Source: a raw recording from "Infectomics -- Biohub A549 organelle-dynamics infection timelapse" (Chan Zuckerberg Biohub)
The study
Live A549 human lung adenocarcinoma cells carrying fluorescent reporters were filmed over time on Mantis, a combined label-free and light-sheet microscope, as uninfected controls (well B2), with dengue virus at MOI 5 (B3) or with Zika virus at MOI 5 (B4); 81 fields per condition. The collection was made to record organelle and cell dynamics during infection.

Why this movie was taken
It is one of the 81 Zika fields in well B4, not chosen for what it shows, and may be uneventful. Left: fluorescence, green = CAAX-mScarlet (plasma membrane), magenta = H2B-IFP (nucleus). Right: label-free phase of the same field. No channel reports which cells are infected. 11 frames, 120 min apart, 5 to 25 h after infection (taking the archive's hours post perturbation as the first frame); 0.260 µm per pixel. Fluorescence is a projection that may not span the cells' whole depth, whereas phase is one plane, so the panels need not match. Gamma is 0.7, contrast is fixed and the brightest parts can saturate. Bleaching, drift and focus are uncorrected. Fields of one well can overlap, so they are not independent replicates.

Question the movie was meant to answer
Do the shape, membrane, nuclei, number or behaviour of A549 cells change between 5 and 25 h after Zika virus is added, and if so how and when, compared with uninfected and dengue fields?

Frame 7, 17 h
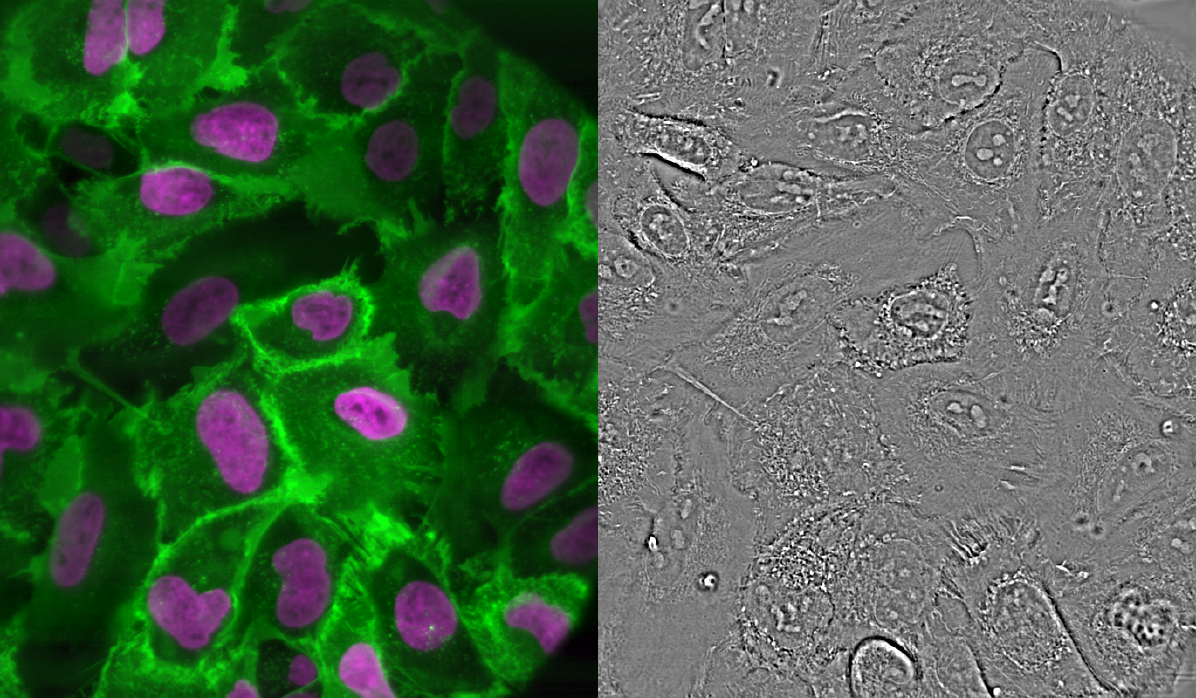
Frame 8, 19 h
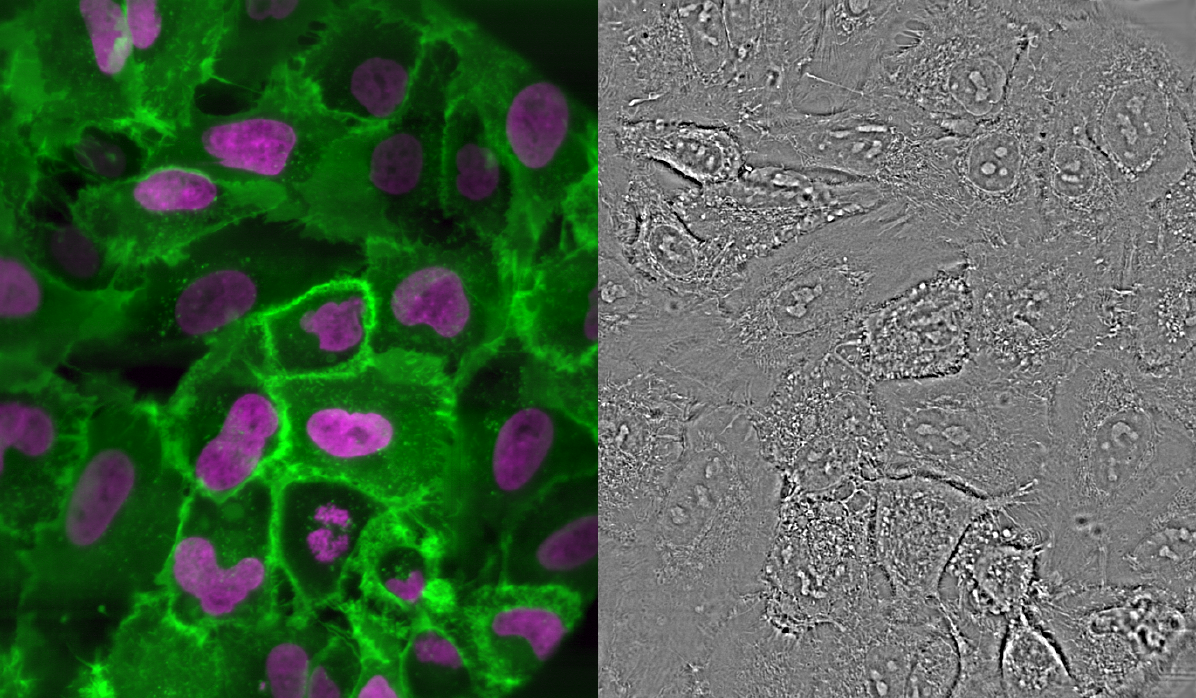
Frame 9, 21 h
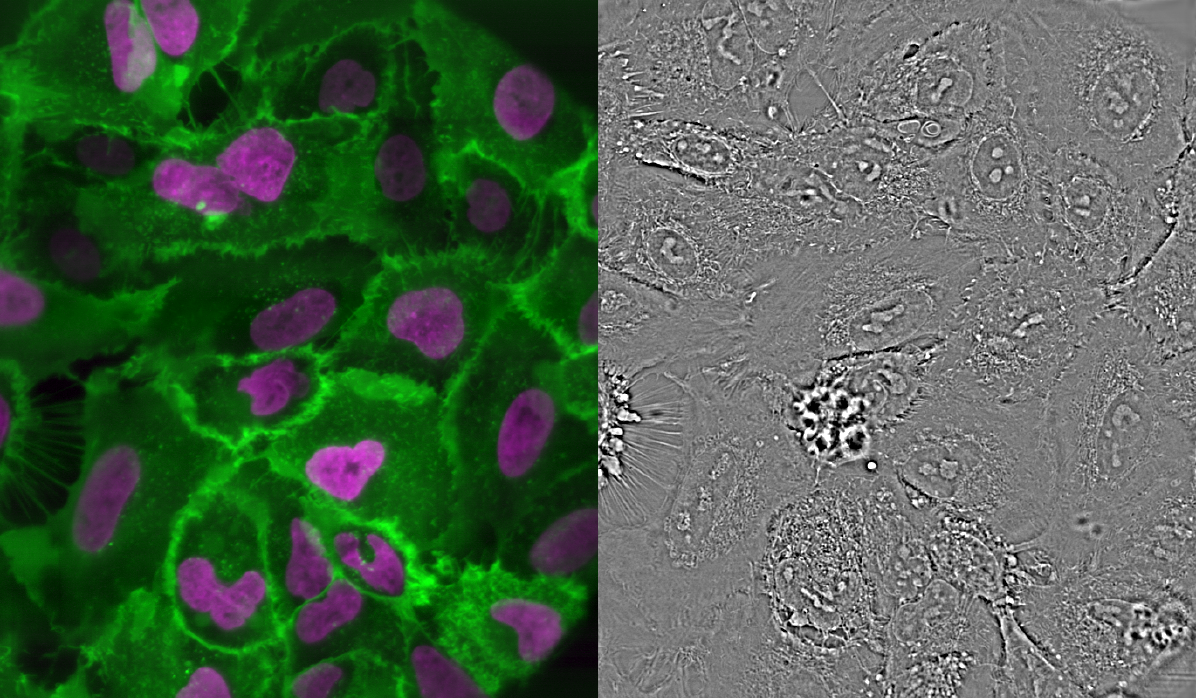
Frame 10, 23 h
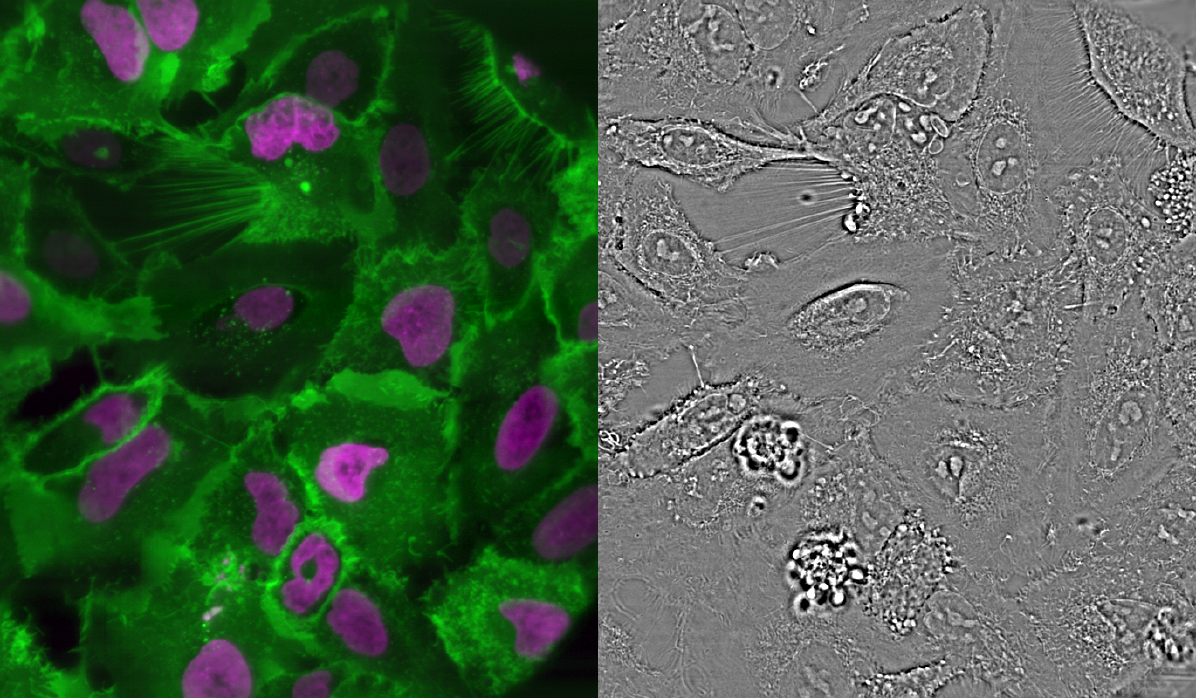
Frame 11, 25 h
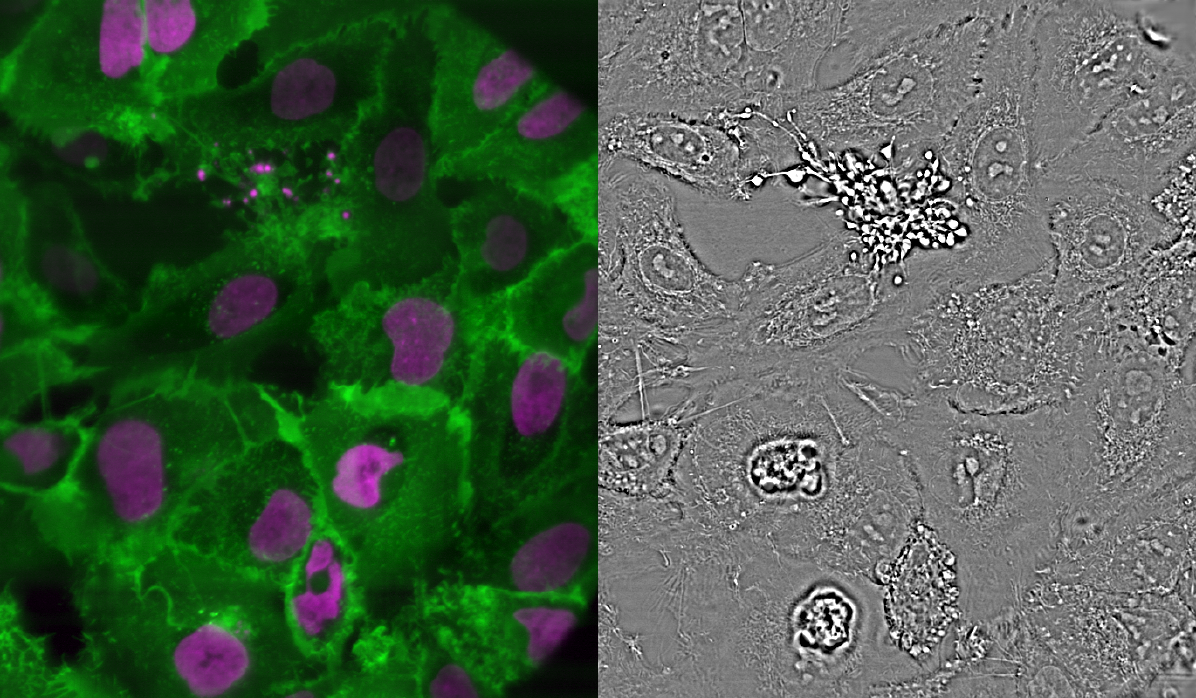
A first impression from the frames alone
A nucleus wraps around a puncta-containing cavity and becomes a ring that lasts in an intact cell. Seen: a crescent nucleus beside a cavity at 19 h, wrapping the cavity at 21 h, and a ring-shaped outline with a dark centre at 23 and 25 h, while the cell stays contracted and granular without fragmenting. Established: Zika's ER-derived compartment can bend nuclei. A closed ring is more extreme and could instead reflect an engulfed body, a trapped centrosomal zone, or a donut nucleus after faulty mitosis. A donut nucleus from faulty mitosis is less likely because no mitotic figure was seen in this cell, though 2 h sampling could miss one.

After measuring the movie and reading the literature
Apparently newborn cell's nucleus closes into a ring
In one cell of one Zika-exposed field, a nucleus that probably came from a division between 17 and 19 h kept a dent beside it and, seen from above, closed around that dent into a ring by 23 h, still a ring at 25 h; whether the virus played any part is untested.

What could not be tested comes first. There is no 3D stack, no frame between 17 and 19 h, and no centrosome, lamin, ER or virus marker. So a through-hole, the division itself and any Zika role are unproven, and all rests on 1 cell.

The shape is real. At 21 h the nucleus is an open C of about 199 µm². It encloses one hole of 9.5-14 µm² at 23 h and 16-23 µm² at 25 h. The hole's H2B is about a tenth of the rim's, and nothing is saturated. Projection could have closed the outline by laying one arm over the other, and at 25 h one bridge is thin and opens at a higher threshold. Projection would not empty the hole, unless nuclear material lay outside the projected depth.

Its history differs from the first reader's account, which thought mitosis unlikely. One large nucleus at 17 h is replaced at 19 h by two small ones of near-equal H2B (248 and 251), centred within 4 pixels of its position, in abutting cells joined by a neck. The crescent is one of them, its puncta-filled notch facing away from the other. I infer a division (about 80%). Measurements against: the pair holds only half the parent's H2B, the ring later holds as much as the whole parent, the sister has half the ring's at 21 h, and a shallow dent with puncta was already there at 15 h. H2B is not conserved in other divisions here either (69% and 139%), so it cannot decide.

In an uninfected field a similar pair appears, at least one a crescent with puncta in its notch. Linked by nearest position, they grow from 75 each to 182 and 195 µm² in 2 h without a ring; here growth is from 69 to 199 µm². The starting shape therefore needs no virus. Another uninfected division gave deeply lobed daughters. Across divisions followed by eye, 1 of 11 daughters became a ring: 1 of 7 Zika, 0 of 4 uninfected, no difference. None of five other movies showed a ring, with a detector that missed this one at 25 h.

The nearest opened paper, PMC10822581, defines the same doughnut nuclei as a chromosomal-instability marker common in cell lines. PMC8699624 reports a toroidal Zika compartment round the centrosome and bean-shaped nuclei at 24 h, which could hold a notch open; nothing here tests that. What remains is one live crescent-to-ring sequence.

Verdict: ring confirmed as an outline; interphase wrapping with mitosis discounted is not supported, though not excluded. Most likely a post-mitotic toroidal nucleus, a new case of a known kind.

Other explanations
The rivals overlap, so these do not add to 100%.
1. Folded or overlapping lobes that only look closed from above: about 35%. For: lobed outline, thin bridge at 25 h, opens at threshold 70. Against: empty hole in two frames 2 h apart.
2. Zika replication compartment at the centrosome contributes, with or without division: about 20%. For: published viroplasm round the MTOC with bean-shaped nuclei by 24 h (PMC8699624); hole enlarges from 23 to 25 h. Against: no infection marker; notch with puncta in an uninfected daughter; 0 of 2 other Zika movies with a ring; deeply lobed daughters also in an uninfected division.
3. Interphase nucleus wraps a cavity without dividing (the first reader's picture): about 17%. For: dent with puncta already at 15 h; H2B of ring equals the parent's at 25 h. Against: nucleus would have to drop from 244 to 69 µm² and recover while an unrelated nucleus of near-equal H2B arrived. Partial projection depth and entry from the lower edge could do this, so it is not excluded.
4. Engulfed body: about 3%; no nucleus or bright membrane ring in the hole.
5. Early apoptosis: about 3%; no condensation or fragmentation by 25 h.
6. Nucleolus, focus or saturation: about 1%; hole near background, two frames, nothing saturated.

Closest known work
Nearest opened: PMC10822581 (QATS): toroidal nuclei are doughnut-shaped with a void of cytosolic components, a marker of chromosomal instability detected in 80% of screened cell lines. Same shape and void; differs in fixed U2OS and HeLa, no infection, no time course. Left as new: one live crescent-to-ring sequence at 2 h steps in an A549 cell; I did not establish that nobody has filmed this, because the original report was not readable.
PMC8032240 (Almacellas 2021, original report): tried, not in the open collection; known only through PMC10822581.
PMC8699624 (passages opened): toroidal Zika viroplasm round centrosome and Golgi in SNB19 cells, nuclei bean-shaped at 24 h. There the ER compartment is the ring, not the nucleus, and the few mitoses seen looked normal.
PMC5303270 (passages opened): extra centriolar foci and multipolar spindles after Zika in HeLa; no ring nuclei in those passages.
PMC13672370 (passages opened): nuclei softened by mitotic slippage are deformed by microtubules; different trigger.
PMC10754076 (not opened): flavivirus compartments converge beside the nucleus.

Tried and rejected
Automatic hole search in six movies: flagged many nucleoli, folds and touching nuclei. On viewing, only the main-movie ring had a near-background enclosed hole. It caught the ring at 23 h and missed it at 25 h, so its negatives are soft; backed by eye in 8 of 11 frames per other movie.
Low-solidity detections: Zika 22/175, 26/142, 31/176; dengue 14/109; uninfected 7/162, 15/191. Higher in Zika, but the same cells recur and touching nuclei are included, so not used.
Daughters followed by eye, not an exhaustive or blind count: main ring 1 and neighbour 2; Zika 004005 2; Zika 008003 2; uninfected 006006 4. One ring of 11. The ring's sister is left out: no hole at 21 h, then lost at the edge.
Condensed nucleus at (329,533) as the ring's parent: rejected, because phase granularity and puncta link the crescent to the ring.
H2B conservation as a proof of division: failed (50%, 69% and 139% of the parent in three divisions).

